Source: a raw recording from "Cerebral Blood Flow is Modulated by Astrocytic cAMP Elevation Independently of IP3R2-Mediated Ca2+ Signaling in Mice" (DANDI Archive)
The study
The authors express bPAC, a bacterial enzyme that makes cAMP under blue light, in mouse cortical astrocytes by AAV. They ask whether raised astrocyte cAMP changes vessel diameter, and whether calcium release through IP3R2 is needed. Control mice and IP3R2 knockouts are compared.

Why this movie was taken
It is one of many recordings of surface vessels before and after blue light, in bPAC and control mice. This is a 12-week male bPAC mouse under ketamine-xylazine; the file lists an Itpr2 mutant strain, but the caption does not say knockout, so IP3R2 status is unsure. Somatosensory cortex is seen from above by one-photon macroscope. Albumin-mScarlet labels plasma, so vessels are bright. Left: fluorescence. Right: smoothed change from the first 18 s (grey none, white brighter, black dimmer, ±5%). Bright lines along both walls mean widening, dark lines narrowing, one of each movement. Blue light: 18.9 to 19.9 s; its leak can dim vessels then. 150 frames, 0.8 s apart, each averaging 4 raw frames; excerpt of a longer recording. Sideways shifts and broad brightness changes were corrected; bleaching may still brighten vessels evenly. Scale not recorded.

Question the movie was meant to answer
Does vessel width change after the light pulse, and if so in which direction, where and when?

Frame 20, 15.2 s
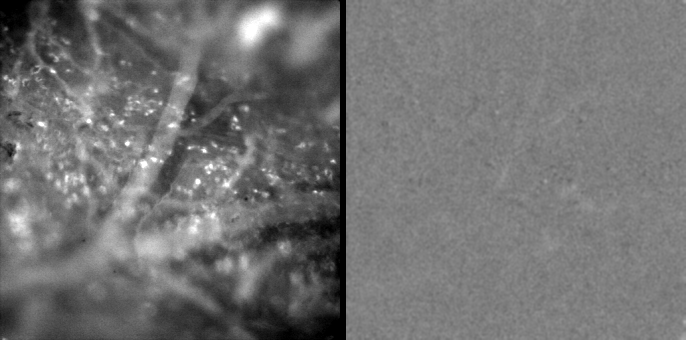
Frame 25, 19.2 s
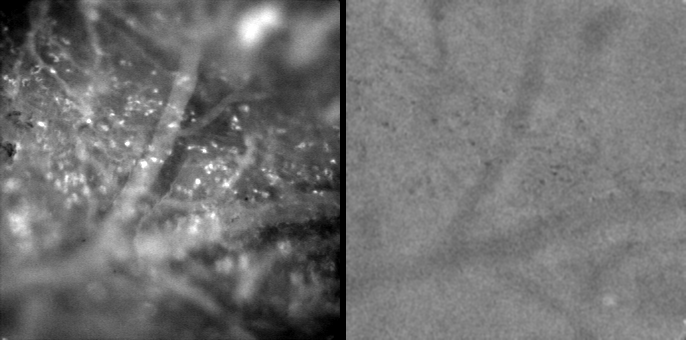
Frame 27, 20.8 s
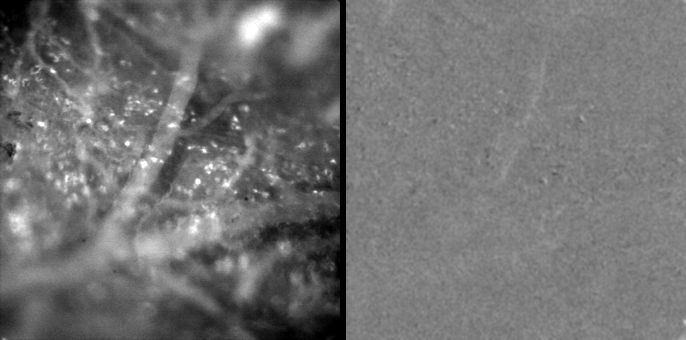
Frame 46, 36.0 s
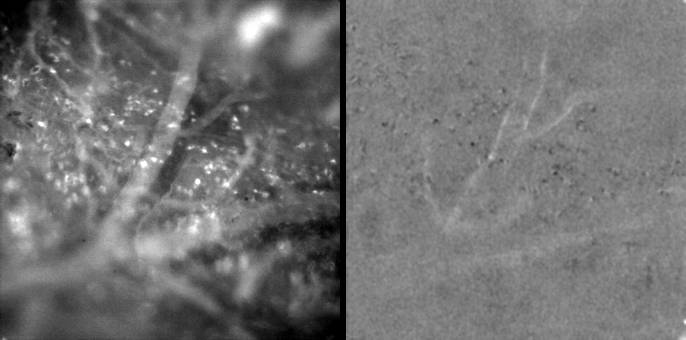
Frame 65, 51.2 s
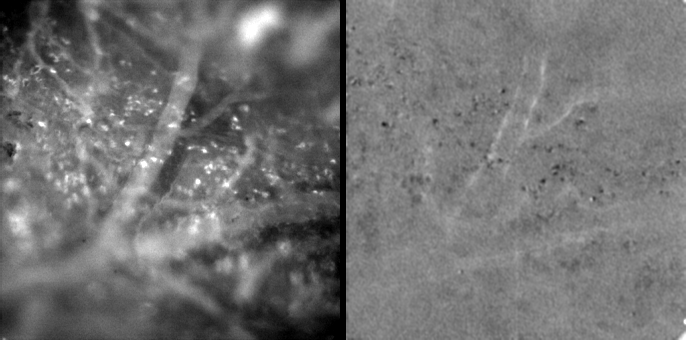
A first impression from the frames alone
Late but step-like widening of a vein-like trunk, about 10 s after the light pulse. Frames: the change map is flat at 27.2 s. By 30.4 s pale lines lie on both trunk walls, and the side branch and broad vessel brighten with them. The notes put nearly all of the rise between 28.8 and 30.4 s, to about 4% above rest. Established knowledge: passive venous distension is usually slow and small, whereas arterial muscle can relax within a second or two. Inference: a long silent lag followed by a fast joint step looks more like a threshold or an upstream switch (arteriolar opening, pressure step, arousal-like event) than a slow rise that tracks astrocyte cAMP. If the trunk is a vein, the speed is unusual. If it is an artery, the vein reading in the notes is wrong. One trial cannot separate this from a chance spontaneous event.

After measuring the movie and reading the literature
Vessel tree widens eight seconds after light pulse
In one recording, about eight seconds after a blue-light pulse meant to raise cAMP in astrocytes, a surface vessel and its branches widened by about 4% within roughly three seconds and stayed wide for about a minute; whether the light caused it, and why it started so late and sharply, is untested.

First, what could not be tested: there is one pulse per movie, and no repeats, no-light trials, vessel markers or blood pressure. Cause therefore stays open.

What is seen is solid. In 1 of 6 movies, a vessel tree widens late and quickly. At 28.0 s the change map is almost flat; by 30.4 s both walls of the upper trunk are bright, with the side branch and the broad vessel. The trunk's width goes from 0.0% at 27.2 s to +3.6% at 30.4 s, its walls moving apart. This is the movie's largest width step, 3.69% against at most 1.38% before the pulse and 2.50% elsewhere. Drift, focus and repeated frames do not explain it; four-frame averaging could only blur it.

The shape is less clean than first described. The walls already sit at about a fifth of their later level from 20.8 to 27 s, and widening continues to +6% at 40.8 s. The mid-trunk alone fits a gradual rise, and the side branch's width shows no clean step. I suspected a slow rise sharpened by natural vasomotion. The tests do not support this: simulations gave so sharp a fit in only 6-16% of cases, and the rhythm has no stable frequency or fitting phase. The sharpness is unexplained.

For a link to bPAC: another bPAC mouse (154) widens along a branching tree, earlier, by 25.6-26.4 s. Three clean large vessels in two control movies change by 0.6% or less, and an injected 4% widening was recovered there at 2.75-3.83%. Against it: the 8 s lag repeats in 0 of 5 movies; the same mouse's other recording has no clean step; joint brightenings occur in several movies, some before light; 154's branch makes a nearly equal change at other times; and control 149 has a vessel that switches on near 28-29 s, though as whole-lumen brightening. I put bPAC at about 50% and a chance or systemic event at about 35%.

The vein label was never tested; sharp moving walls and branching suit an artery, by inference.

The source paper was not found; its title makes blood-flow change after astrocyte cAMP its central claim. The nearest paper opened, PMC10487464, used the same plasma label and a blue LED with a calcium-linked tool, and saw dilation in controls too. PMC8270975 warns that single-trial responses can be small beside 0.1 Hz fluctuations. Only the late fast start in one trial is left as new, and it is unrepeated.

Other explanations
Causes:
1. Spontaneous or systemic event, unrelated to bPAC: about 35%. For: near-synchronous vessels; joint steps in other movies, including before light (193 at 4.0 s, 178 at 7.2 s, 151 at 15.2 s) and in control 149 at 21.6, 27.2 and 41.6 s; lag does not repeat. Against: biggest step in its movie, lasts about a minute; large control vessels do not widen.
2. Blue light or heat itself, or sensing of the light: about 10%. For: light alone dilates arterioles in PMC5290324, and controls dilated to a blue LED in awake mice in PMC10487464. Against: 8 s delay; no widening of three large vessels in two controls here.
3. Drift, focus, bleaching or processing: under 5%.
Shape, whatever the cause:
4. Delayed threshold or upstream switch downstream of cAMP: about 10%. For: the fast-step fit. Against: part of the rise precedes it; not repeated; the one candidate earlier vessel was too noisy.
5. Slow rise sharpened by vasomotion: possible, now weak.
6. Unusually fast venous distension: under 5%; vein identity was never shown.
Unexplained: in control 149 a blurred vessel jumps on near 28-29 s and off at 37.6 s. Its whole lumen brightens, not two walls; cause unknown. It shows that abrupt events near this time also occur without bPAC.

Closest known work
Nearest opened: PMC10487464 (passages). Same: AAV albumin-mScarlet plasma label, blue LED, one-photon view, astrocyte optogenetics. Differs: Optoα1AR (Gq/calcium), awake, dilation within 0-10 s, also in controls (14.5% vs 17.9%). What is left as new here is only the late, fast start in one cAMP-tool trial.
PMC4468581 (passages): ChR2 in astrocytes, anaesthetised mice; flow onset 0.7-1.7 s. Much faster; flow, not diameter.
PMC5290324 (passages): blue light alone dilates surface arterioles, not veins, in naive mice. Rival cause.
PMC8270975 (passages): single-trial vessel responses are often small beside ~0.1 Hz baseline fluctuations, so trials are averaged before fitting onset; onsets vary widely. The same limit applies here.
PMC12554215 (search abstract only, not opened): photoactivated cyclase in cortical astrocytes; synapses and proteomics.

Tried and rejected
Tests that cannot be run: repeated pulses, no-light trials, smooth-muscle marker, flow direction, blood pressure, full 5 Hz frames.
Vasomotion-phase explanation: tested and not supported. Sideways motion, focus jump, spliced frames: rejected. Order of onset between vessels: below one frame. Thin wiggly vessel as trigger: too noisy. Automatic wall-pixel selection mixes bleaching with widening; guide only. Half-height widths in 193, 151 and the 178 diagonal were too noisy or misplaced and are not evidence of absence. The 154 trunk width (overlapping shoulder) missed a change its wall map shows, so width nulls are used only for 149 vertical, 149 main and 178 lower, which passed an injection test.
Processing: each frame averages 4 raw frames (0.8 s), so averaging could blur a faster step but not create a 3 s rise; broad-brightness correction and a fixed baseline could offset whole vessels but not move two walls apart. The excerpt holds one pulse and 19 s of baseline, too little to rate chance events.

